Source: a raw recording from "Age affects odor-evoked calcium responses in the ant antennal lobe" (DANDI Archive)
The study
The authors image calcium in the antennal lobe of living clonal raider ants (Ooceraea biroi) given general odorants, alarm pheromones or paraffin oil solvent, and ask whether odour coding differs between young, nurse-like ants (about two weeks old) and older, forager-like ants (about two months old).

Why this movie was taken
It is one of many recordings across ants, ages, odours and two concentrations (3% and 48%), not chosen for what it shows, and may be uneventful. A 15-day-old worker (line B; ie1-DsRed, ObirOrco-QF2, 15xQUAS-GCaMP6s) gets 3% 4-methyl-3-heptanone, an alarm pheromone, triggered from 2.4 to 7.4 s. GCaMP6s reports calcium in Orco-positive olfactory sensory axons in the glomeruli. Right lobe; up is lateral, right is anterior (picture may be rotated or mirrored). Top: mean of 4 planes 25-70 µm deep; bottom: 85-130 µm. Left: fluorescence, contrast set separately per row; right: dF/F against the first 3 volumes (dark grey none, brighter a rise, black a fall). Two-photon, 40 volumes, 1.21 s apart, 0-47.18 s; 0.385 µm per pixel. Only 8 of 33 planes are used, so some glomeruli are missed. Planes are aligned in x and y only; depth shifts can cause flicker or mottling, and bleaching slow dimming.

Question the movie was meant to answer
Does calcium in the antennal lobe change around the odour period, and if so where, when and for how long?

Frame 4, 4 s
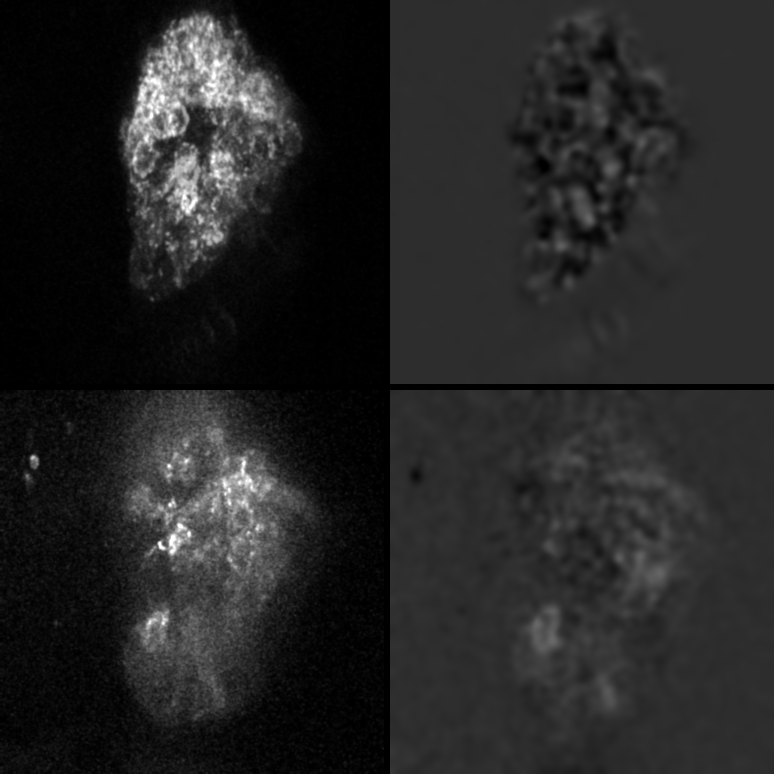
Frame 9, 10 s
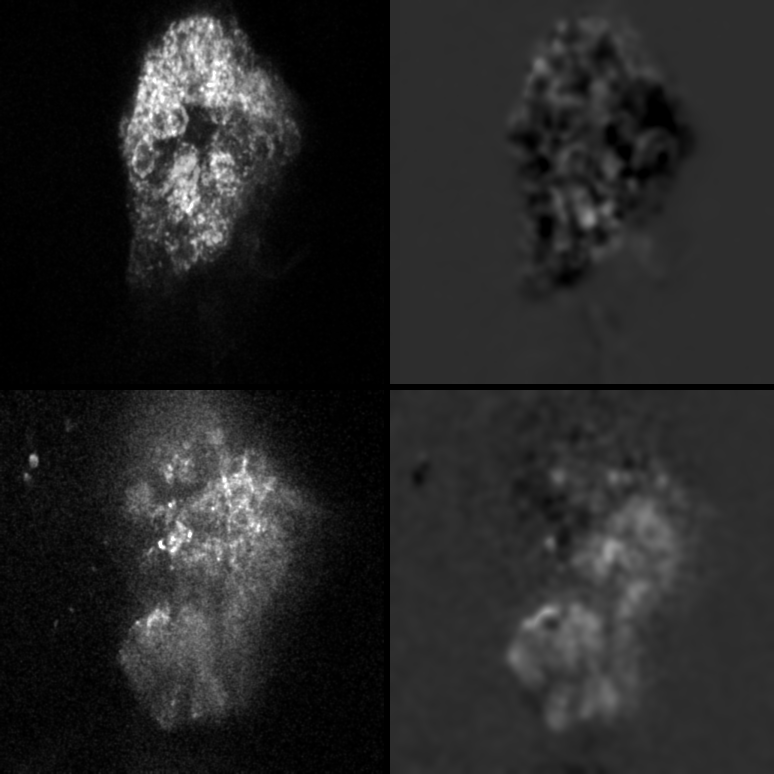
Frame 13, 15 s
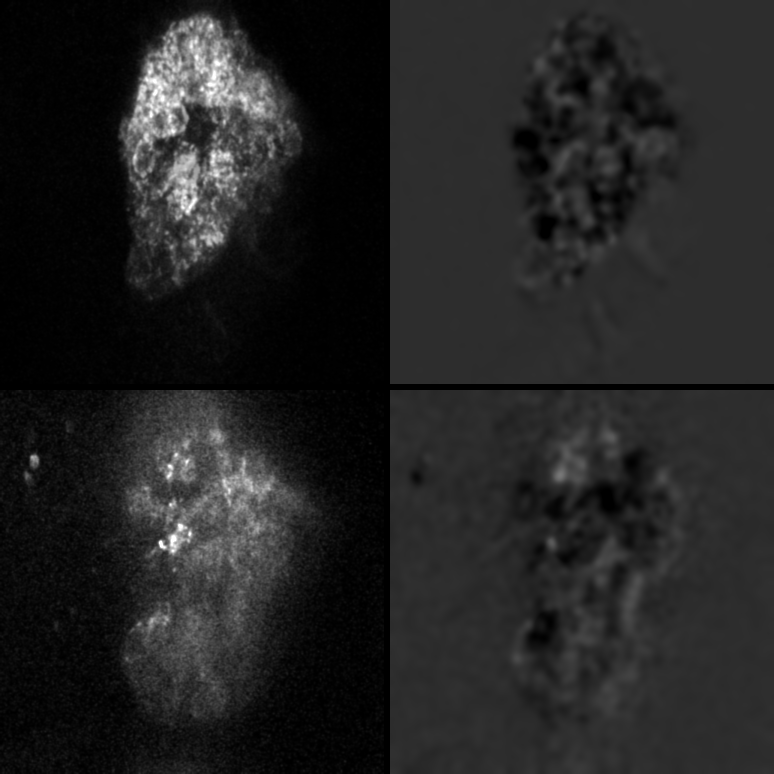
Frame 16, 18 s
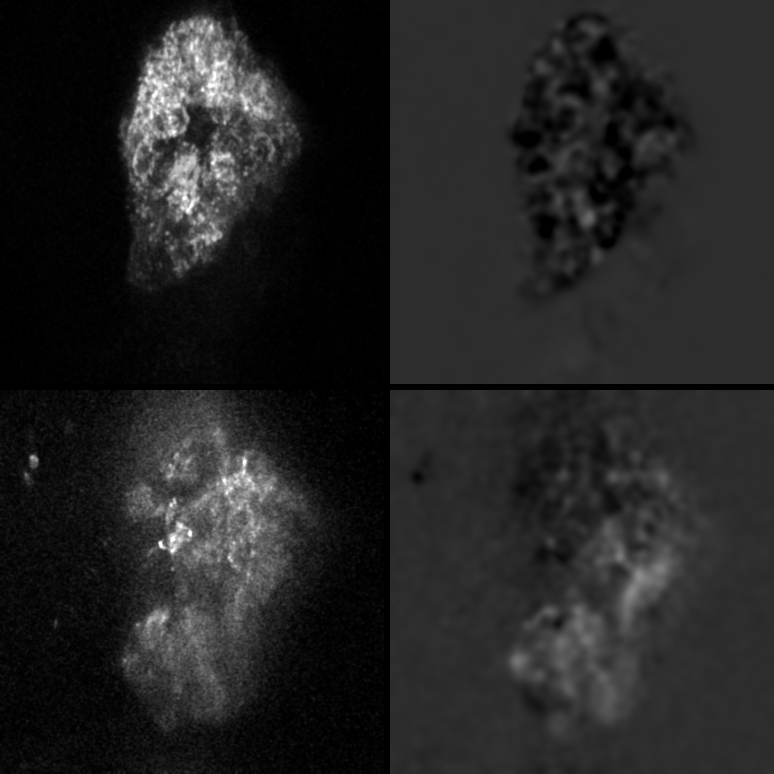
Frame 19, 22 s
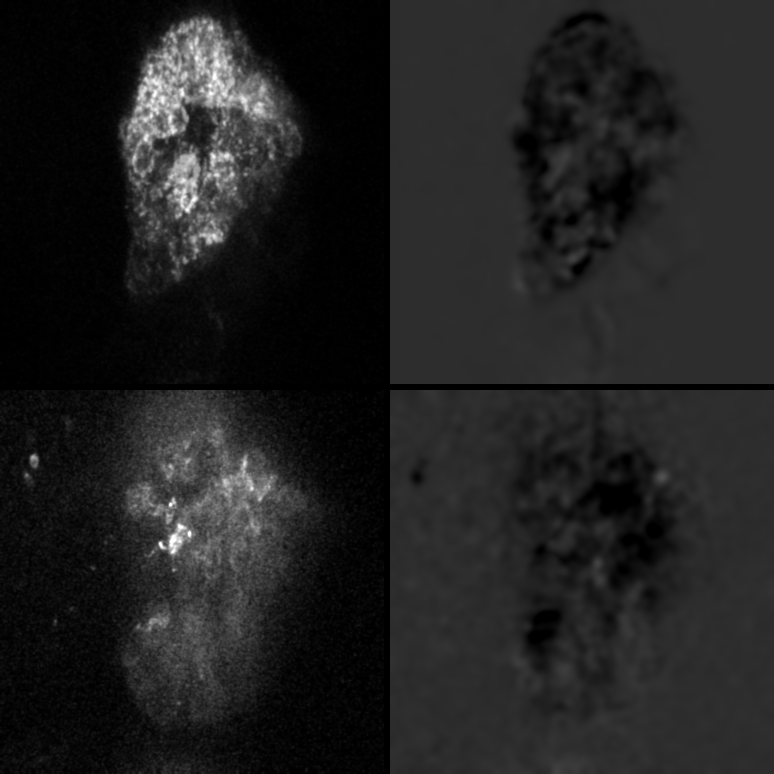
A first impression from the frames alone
Broad deep rise that starts about 5 s after the trigger and outlasts the odour by about 12 s. Seen: medial and anterior neuropil brighten together from 7 s, hold 25-30% above baseline to 12-13 s, drop for one volume at 15 s, return lower at 16-19 s and fade by 21-22 s. No later episode, including the 28 s tilt-like medial gain of about 7%, is as large or long. Established: alarm pheromones are reported to activate few glomeruli in this ant. A broad rise is therefore unexpected. It could be scattered light from a few active glomeruli, diffuse axonal calcium, or movement triggered by the pheromone. It is probably partly calcium.

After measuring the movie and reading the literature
Deep antennal lobe brightens after alarm pheromone, motion-contaminated
After a 5-second puff of alarm pheromone, the deep part of this young ant's smell centre brightened for about 13 seconds; two of three other trials with the same odour also brightened, but no available test can separate nerve-ending calcium from the brain shifting in depth, which changed brightness in the same places before the odour and later.

The tests that would decide between calcium and movement - depth registration of all 33 planes, a calcium-independent label, solvent trials - could not be run, and the best substitute came out against calcium in this ant.

The brightening itself is real in the pixels. Deep medial and anterior regions of this lobe rise at frame 7 to about 20-30% above the first three volumes, fall to -2% for one volume at 14.5 s, partly return and end by about 20 s. The best six-volume window is 25% after detrending, against 5% elsewhere.

The same regions swing without odour. The first volume is 19% (medial) and 27% (anterior) brighter than the next two; its map correlates with the response at 0.72, or 0.63 with a disjoint baseline. At frame 13 the rise vanishes and returns within two volumes while lateral glomeruli and shallow planes hardly change. GCaMP6s should not do this (inference), so depth shift can change brightness by as much as the claimed response. The ant's second pheromone trial brightens at similar sites, but the first movie's pre-odour map predicts that pattern (0.57) as well as its response does (0.52), and the partial correlation is 0.30. The display averages four planes 15 µm apart, aligned only sideways, and could have produced the breadth.

Some calcium remains likely. Counting this movie, 3 of 4 trials with this odour, in 2 of 3 ants, show a broad deep rise. The cleanest is rec_16038685: onset at frame 5, a spot at +145%, and a map unrelated to its pre-odour change (r=-0.01), although its shallow structure drifts later, so its long tail is less secure. The third ant shows only a focal spot. Ethanol in the same ant shows no rise, but its deep signal is almost three times dimmer. A depth proxy and a mode-removal test pointed opposite ways, and neither can discriminate.

I put a mixture of limited deep calcium and depth shift at about 50%, mostly movement at 38%.

The delay is ordinary: the authors take frames 1-5 as baseline, 9-14 as peak, and integrate to frame 40. Slow return over seconds is known in ant projection neurons. The nearest paper, the source, reports sparse alarm-pheromone responses and, in young ants, very broad responses to two general odorants at 48%, and excluded some trials for motion. What would be new is a broad deep component to 3% alarm pheromone, and that is not shown here.

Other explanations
1. Mostly depth shift, by chance or triggered by the pheromone: about 38%. For: pre-odour, drop and late maps match, and predict the second trial equally well; modes learned outside the window absorb 83% of response energy, leaving -1 to 6%. Against: a clean onset in one other ant. The mode test cannot decide, since it also absorbs 86% of that ant's response.
2. Truly diffuse calcium in many deep axons: about 7%. For: in rec_16038685 the rise is 46 units at 16-24 µm and 38 at 32-40 µm from the spot (316); in rec_16035055 a focal spot (147) has no halo (-0.6 at 8-12 µm), so in-plane scatter need not give one. Against: not separable from glomeruli in skipped planes; the paper finds few responders.
3. Spontaneous or arousal-linked calcium: about 4%. It could explain the pre-odour swing; no such event with ethanol (weak).
4. Bleaching, saturation, laser change, sideways drift: about 1%. Wrong sign, not shared by shallow planes or lateral glomeruli, shift below 1 px.

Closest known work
Nearest: PMC11265976 (opened): same data, line, odour and age. Same: responses after frame 5 measured at frames 9-14; broad activation occurs in young ants. Differs: breadth reported for two general odorants at 48%, not 3% alarm pheromone. Left as new: only a possible broad deep component to this pheromone, unproven.
PMC2841603 (passages opened): Camponotus fellah projection neurons, most responses phasic-tonic with return over several seconds after a 1 s odour, some prolonged. Same: outlasts the odour. Differs: species, second-order neurons, glomerulus-specific, general odorants.
PMC7318612 (passages opened): depth shifts of several microns change two-photon intensity of small structures and the apparent correlation with running. Same: artefact class. Differs: mouse synapses.
The companion Cell 2023 paper (ref 18) was not found by search, and the id tried was not in the open collection.

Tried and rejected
Same-ant spatial repeat as proof of calcium: rejected, since the pre-odour map predicts the second trial equally well. Fine-structure depth proxy: does not explain the rise, but is no better than a time trend in held-out frames. Projecting out out-of-window modes: removes the rise, but also most of rec_16038685's response. Posterior-medial edge spot as a glomerulus (+34 to +86% in frames 7-12): also +68% at 28 s, at most +46% in the repeat, at the dim lobe edge; not claimed. Ethanol as control: weak, dimmer deep signal. ie1-DsRed channel, skipped planes and solvent trials: not available. Averaging four planes 15 µm apart and aligning only in x and y could by itself produce a broad brightening when tissue shifts in depth; not excluded.

